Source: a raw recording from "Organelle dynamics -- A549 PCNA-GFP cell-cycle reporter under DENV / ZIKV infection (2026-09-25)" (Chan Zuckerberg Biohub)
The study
Live A549 human lung adenocarcinoma cells, endogenously tagged with PCNA-GFP, were left uninfected or infected with Dengue or Zika virus at MOI 5 (70,000 cells seeded per well) and imaged in 3D on the mantis correlative label-free and light-sheet microscope. The collection follows a cell-cycle reporter under infection.

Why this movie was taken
It is one of 33 fields of the uninfected control well, not chosen for what it shows, so it may be uneventful. Left panel: PCNA-GFP fluorescence (white), a reporter of DNA replication foci in S phase. Right panel: label-free phase of the same field, one plane. There are 91 frames, 30 min apart, from 3 h to 48 h after the other wells were infected; 0.227 µm per pixel. Fluorescence is a projection that may not span the cells' whole depth, reduced in size and shown at gamma 0.55 with fixed contrast; the brightest parts can saturate. Bleaching, drift and focus are uncorrected. No channel reports infection. Fields of one well can overlap, so they are not independent replicates.

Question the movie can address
How do the PCNA signal and the cells' appearance behave over time without virus, as a reference for the infected wells?

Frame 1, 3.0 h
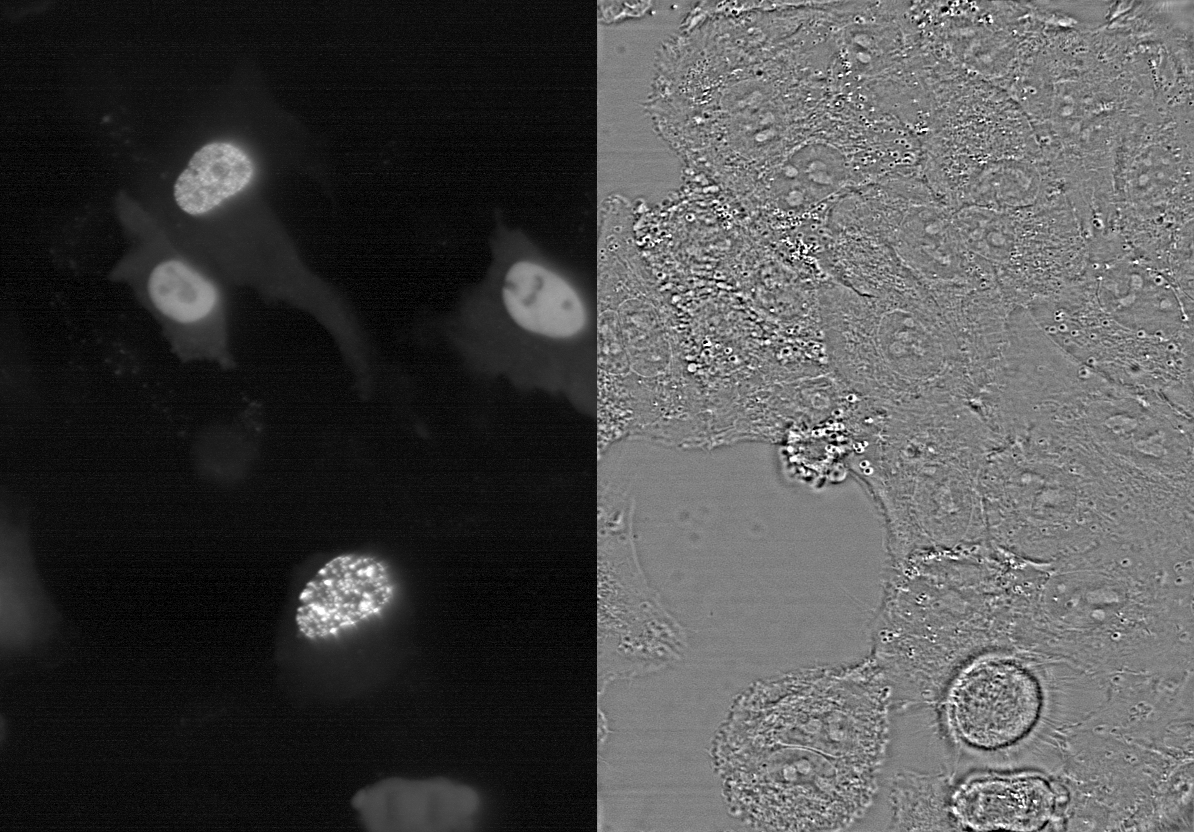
These A549 cells, an epithelial line from a lung adenocarcinoma, are growing without virus as a sheet with open gaps that still leave room to spread and divide. PCNA is the sliding clamp that holds DNA polymerases on the template. Known from other work, it is spread through the nucleoplasm in G1 and G2, gathers into many fine foci in early S, forms fewer and larger foci later in S, and disperses through the cell at mitosis. Dengue or Zika infection could disturb that sequence, so this well provides the baseline.

The cells are cycling out of step. One nucleus has a fine, mottled PCNA texture, suggesting early to mid S, while another carries coarse, bright foci, probably mid to late S. Two others have smooth PCNA that spares the nucleoli, so they are in G1 or G2, which one frame cannot separate. At the lower edge, a compact, elongated cell with diffuse PCNA and no distinct nucleus is probably dividing. A rounded neighbour may be mitotic too, but it lacks detectable PCNA-GFP, as do most nuclei visible in phase. The reporter therefore follows only a minority of cells. A shrunken, granular cell at the gap's edge may be dying, so uninfected cultures probably have some background death.

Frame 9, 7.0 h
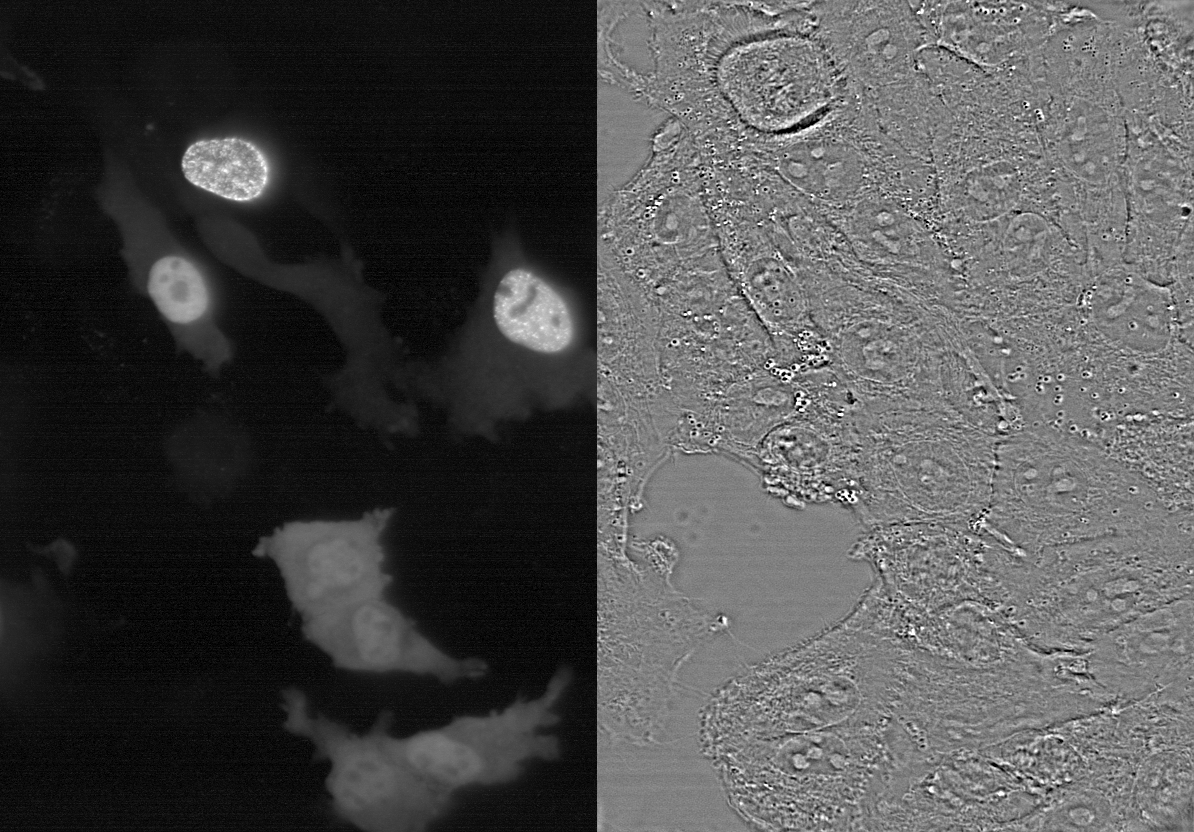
One cell has gone from late S phase through division in about 3.5 h. Its coarse PCNA foci thinned by 3.5 h and were gone by 4.5 h as replication finished, so its G2 was brief, about 1 to 2 h. It rounded by 5.5 h with PCNA dispersed through the cell, as expected once the nuclear envelope breaks down, and by 6.5 h was spreading as two daughters. Their nuclei hold only slightly more PCNA than the cytoplasm, probably because import has just resumed. The lower dividing cell has likewise produced two spread daughters.

The smooth nucleus at the right edge gained fine foci between 6.5 and 7.0 h, so it had been in G1 and has now entered S. The mottled upper nucleus now concentrates PCNA along its rim, suggesting mid S. The other smooth nucleus remains unresolved.

The granular cell I thought might be dying has flattened and persisted, weakening that reading. Spreading cells are narrowing the gap.

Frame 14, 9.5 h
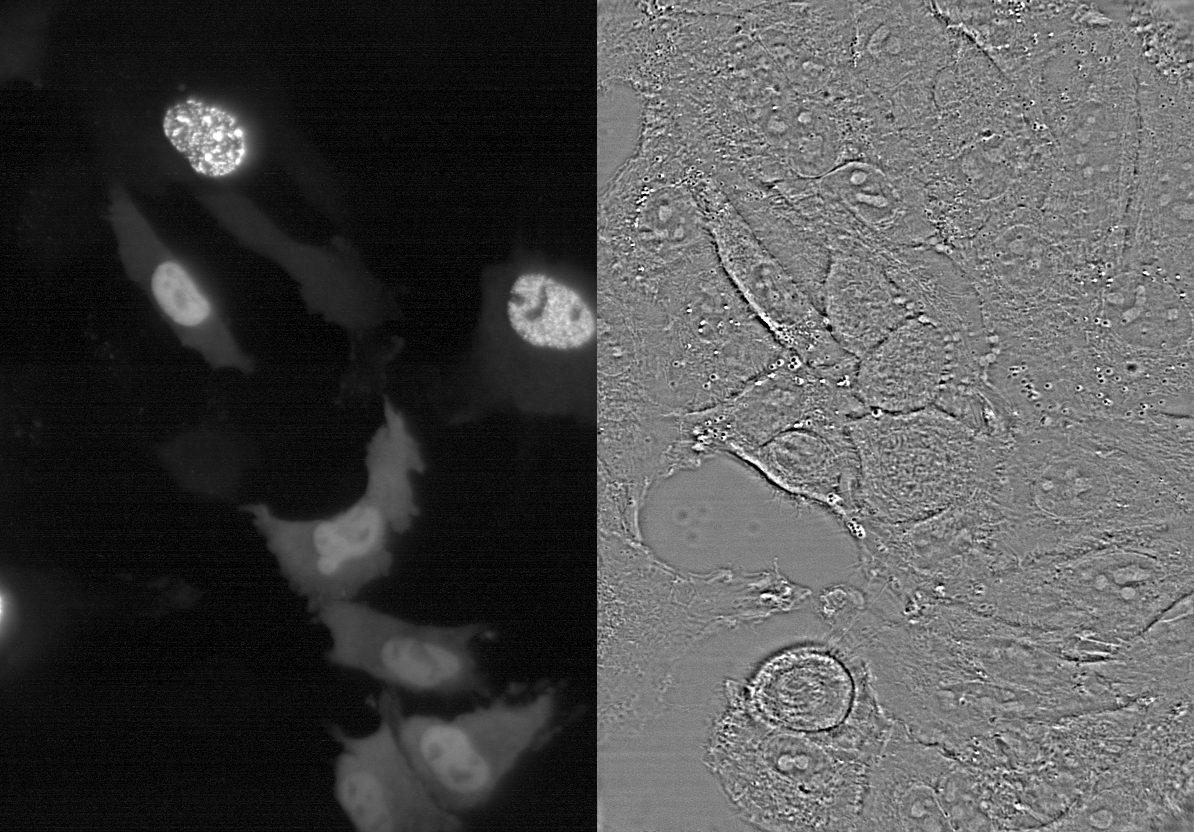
Replication is progressing in order in the two S-phase cells. In the upper nucleus, the rim-enriched mid-S pattern gives way from about 8.5 h to fewer, larger foci, prominent by 9.5 h. This suggests late S, when, as known from other work, heterochromatin is copied. The nucleus at the right edge gained sharper foci by 7.5 h and still has a dense, fine pattern, so it remains in early S. The smooth nucleus stays unresolved.

Both pairs of daughters now hold more PCNA in the nucleus than in the cytoplasm, supporting continued import after mitosis, and their lack of foci fits G1. The central pair has also migrated apart.

Cells without detectable PCNA-GFP are dividing too. The rounded cell at the top had divided by 7.5 h; another rounded by 9.0 h and was two flattened cells at 9.5 h, while a cell bordering the gap has just rounded, probably entering mitosis. Spreading cells have bridged the gap, splitting it.

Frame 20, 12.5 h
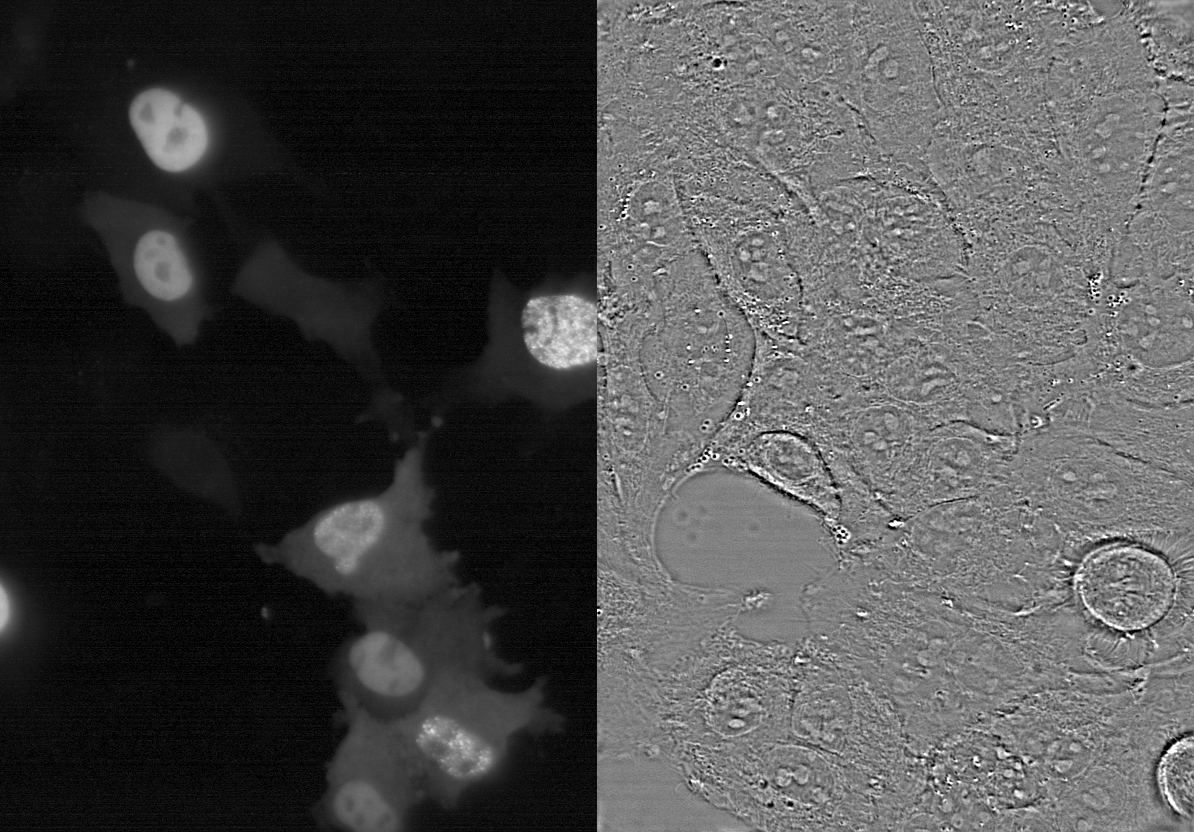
Replication has ended in two cells and is starting in two others. The upper nucleus kept its large late-S foci to 10.5 h, had only scattered ones at 11.0 h and was nearly smooth by 11.5 h. It is now in G2, its PCNA released from the last heterochromatin as synthesis finished, after about 2.5 h of late S. A nucleus partly in view at the left edge carried bright foci at 10.0 to 10.5 h and was smooth by 11.0 h. The right-edge nucleus is still replicating about 5.5 h after entry; its pattern is coarsening, probably toward mid S.

Between 12.0 and 12.5 h, foci appeared in the upper central daughter and, more coarsely, in the right-hand lower daughter. Both probably entered S, giving the central cell a G1 of about 6 h and the lower one about 9 h. Their apparent sisters remain smooth, so shared birth did not fix S entry. The unresolved smooth nucleus has lacked foci for 9.5 h, favouring long G1 or quiescence over G2.

The rounded gap-border cell had divided by 10.0 h, confirming mitosis, and another PCNA-GFP-negative cell was separating its chromosomes at 11.5 h. Two more have now rounded, one held by retraction fibres, probably in mitosis.

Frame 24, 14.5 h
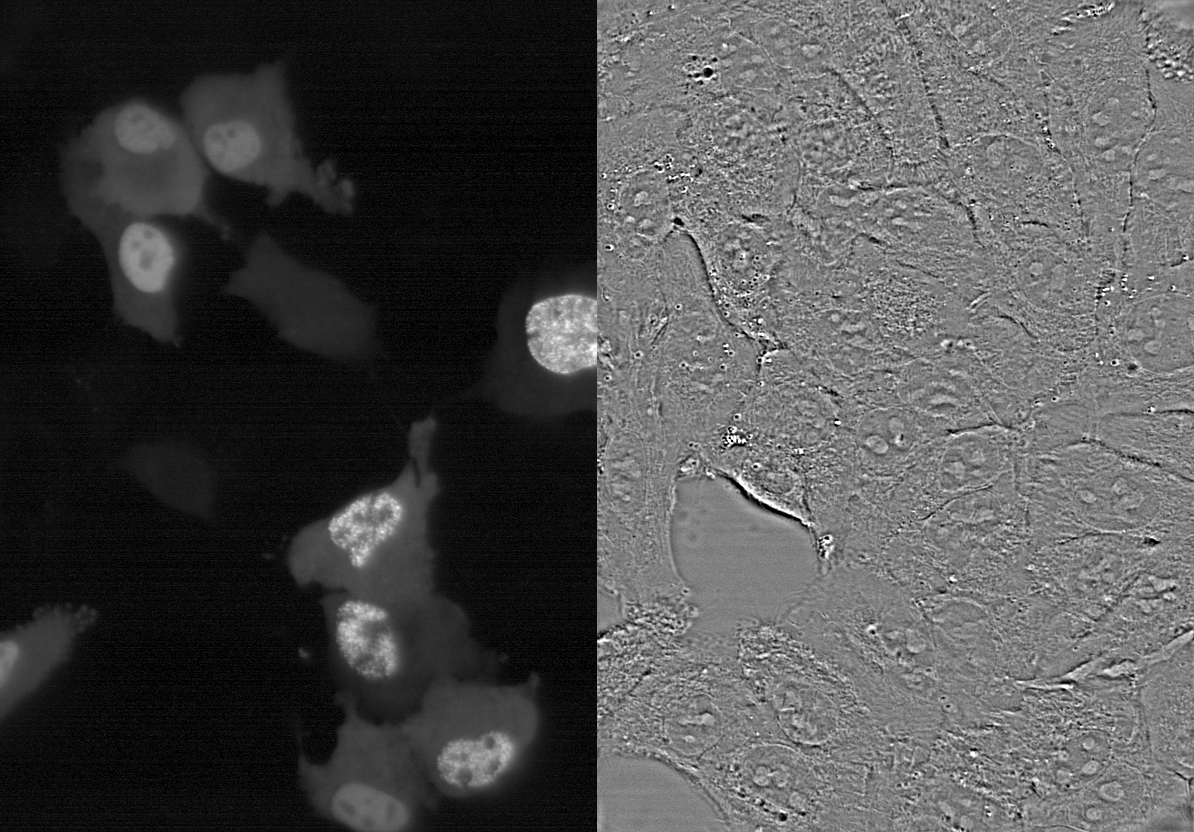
The upper cell has finished the cycle followed here: its nucleus stayed smooth to 13.0 h, the cell was round with PCNA dispersed at 13.5 h, and two spreading daughters with re-formed nuclei were present at 14.0 h. G2 therefore lasted about 1.5 to 2 h, close to the earlier cell's. The darker zone inside the round cell is probably condensed chromosomes, which exclude free PCNA. By 14.5 h the daughter nuclei hold more PCNA than their cytoplasm and show nucleoli, fitting early G1. The cell at the left edge, smooth since 11.0 h, probably divided too, dispersing its PCNA at 13.5 h after a G2 of about 2.5 h and then spreading with a nucleus again.

Of the four earlier daughters, a third, the lower central one, entered S between 13.0 and 13.5 h, only about 1 h after the first two. Any difference between sisters can thus be a short delay; the lowest nucleus is still smooth. The right-edge nucleus remains in S after more than 7 h. The unresolved smooth nucleus has not changed, strengthening long G1 or quiescence.

The PCNA-GFP-negative cell with retraction fibres has divided and flattened.

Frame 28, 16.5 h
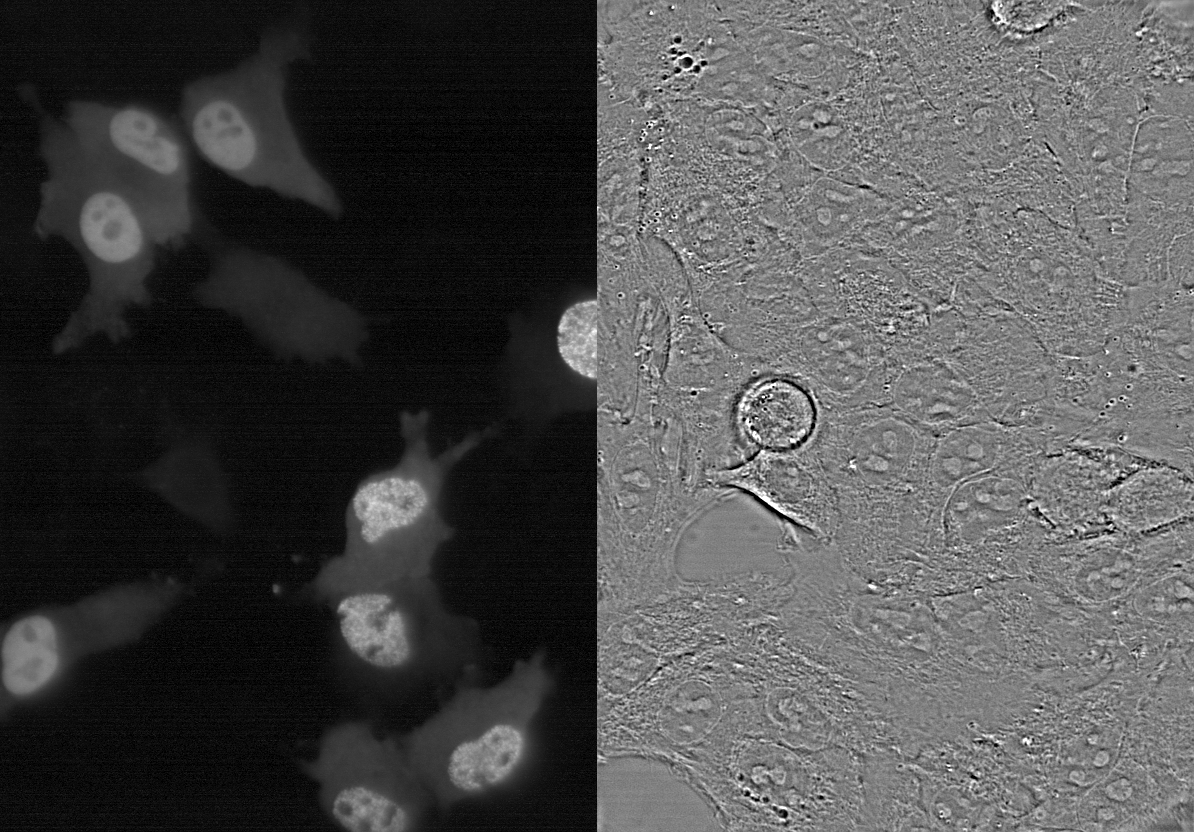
All four daughters of the two earliest divisions are now copying DNA. The lowest nucleus, smooth at 14.5 h, gained foci by 15.0 h, about 2.5 h after its apparent sister, so the lag between sisters was modest. In the central pair, separate bright clusters gave way by 15.5 to 16.5 h to a denser, more even PCNA texture, probably as replication spread through more of the euchromatin in early S; a small focus shift could add to this. The right-edge nucleus, leaving the field, still has many small foci about 9.5 h after entering S, without the few large foci of late S.

The newborn upper daughters, the left-edge cell and the unresolved smooth nucleus all lack foci, fitting G1, or quiescence for the last.

PCNA-GFP-negative cells keep dividing: a pair appeared near the top at 15.0 h and had flattened by 15.5 h, and a cell round at 16.0 h on the right was a spreading pair at 16.5 h. Another beside the shrinking gap stays round, probably in mitosis.

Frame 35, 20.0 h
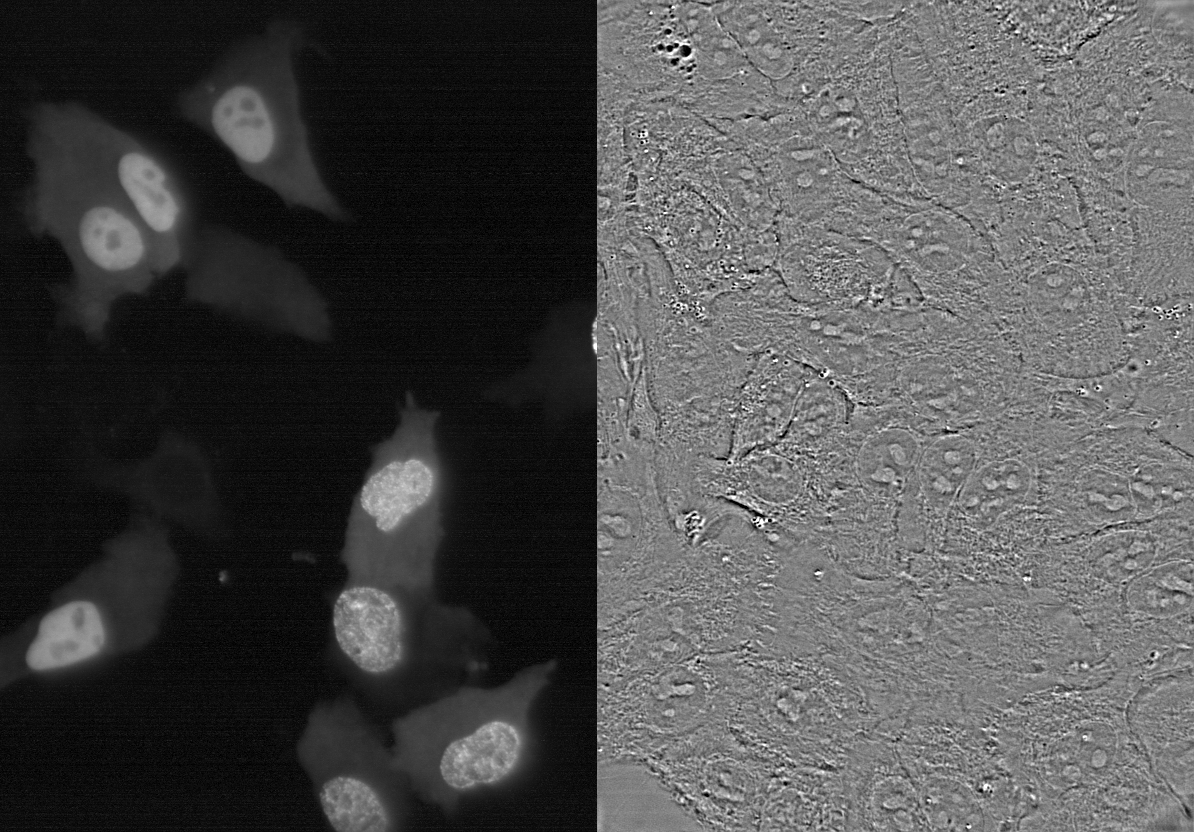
The four daughters are moving through S phase at a similar pace. The lower central nucleus now has a mottled pattern with PCNA along its rim, suggesting mid S about 6.5 h after entry, as replication probably shifts toward peripheral chromatin. The other three keep dense, fine foci, and none has the few large foci of late S. The right-edge nucleus has nearly left the field, so its S length cannot be measured.

The upper daughters and left-edge cell still lack foci about 6 h after division, roughly when the first central daughter entered S. One upper nucleus narrowed and turned against its neighbour, probably from crowding.

Division and spreading have closed the central gap. The round PCNA-GFP-negative cell beside it split by 17.0 h and had flattened by 17.5 h; another pair appeared near the lower gap at 19.0 h and was spreading by 19.5 h. Two dim cells never concentrate signal in a nucleus, so theirs may be autofluorescence rather than tagged PCNA.

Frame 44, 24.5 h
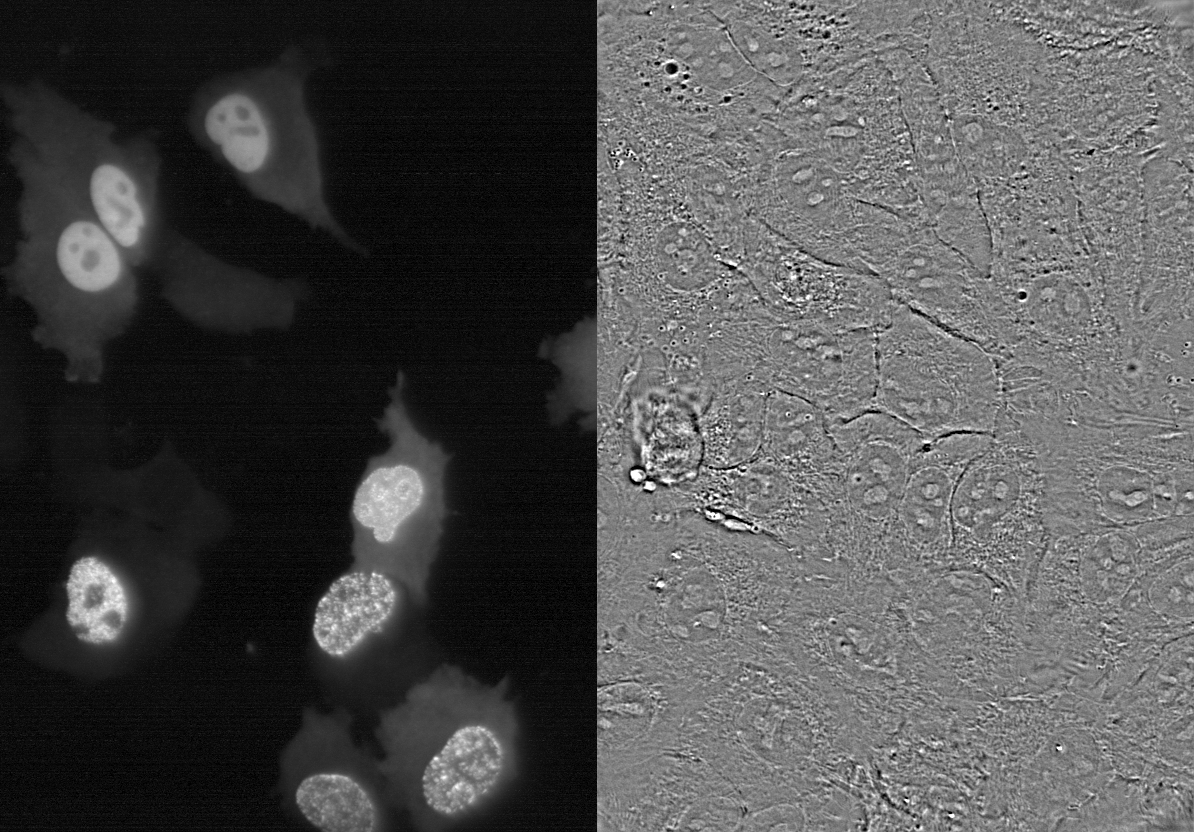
The cell at the left margin has begun replicating its DNA. Its PCNA was smooth until 22.0 h, bright clustered foci were present by 23.0 h, and by 24.5 h they filled more of the nucleus, probably as further origins fired. The central pair also went from clusters to a denser texture. If this is the cell that divided near 13.5 h, its G1 lasted about 9 h, against about 6 to 7 h there. The three upper nuclei remain smooth, so the newborn daughters have passed 10 h without entering S, showing that G1 varies widely even without virus.

The older S-phase cells are advancing at different rates. The lower central nucleus now has sharp, separate foci, suggesting a shift from mid toward late S about 11 h after entry. A tiny PCNA-positive bud has projected from its edge since about 21.5 h, possibly chromatin partly outside the main nucleus. Its sister lost many bright foci after 22.0 h, leaving PCNA at the rim and around nucleoli, which fits mid S. Both lower nuclei still hold foci, so none of the four has finished.

A PCNA-GFP-negative cell at the left retracted by 24.0 h and is now rounded and rough-surfaced; mitosis or death remains possible.

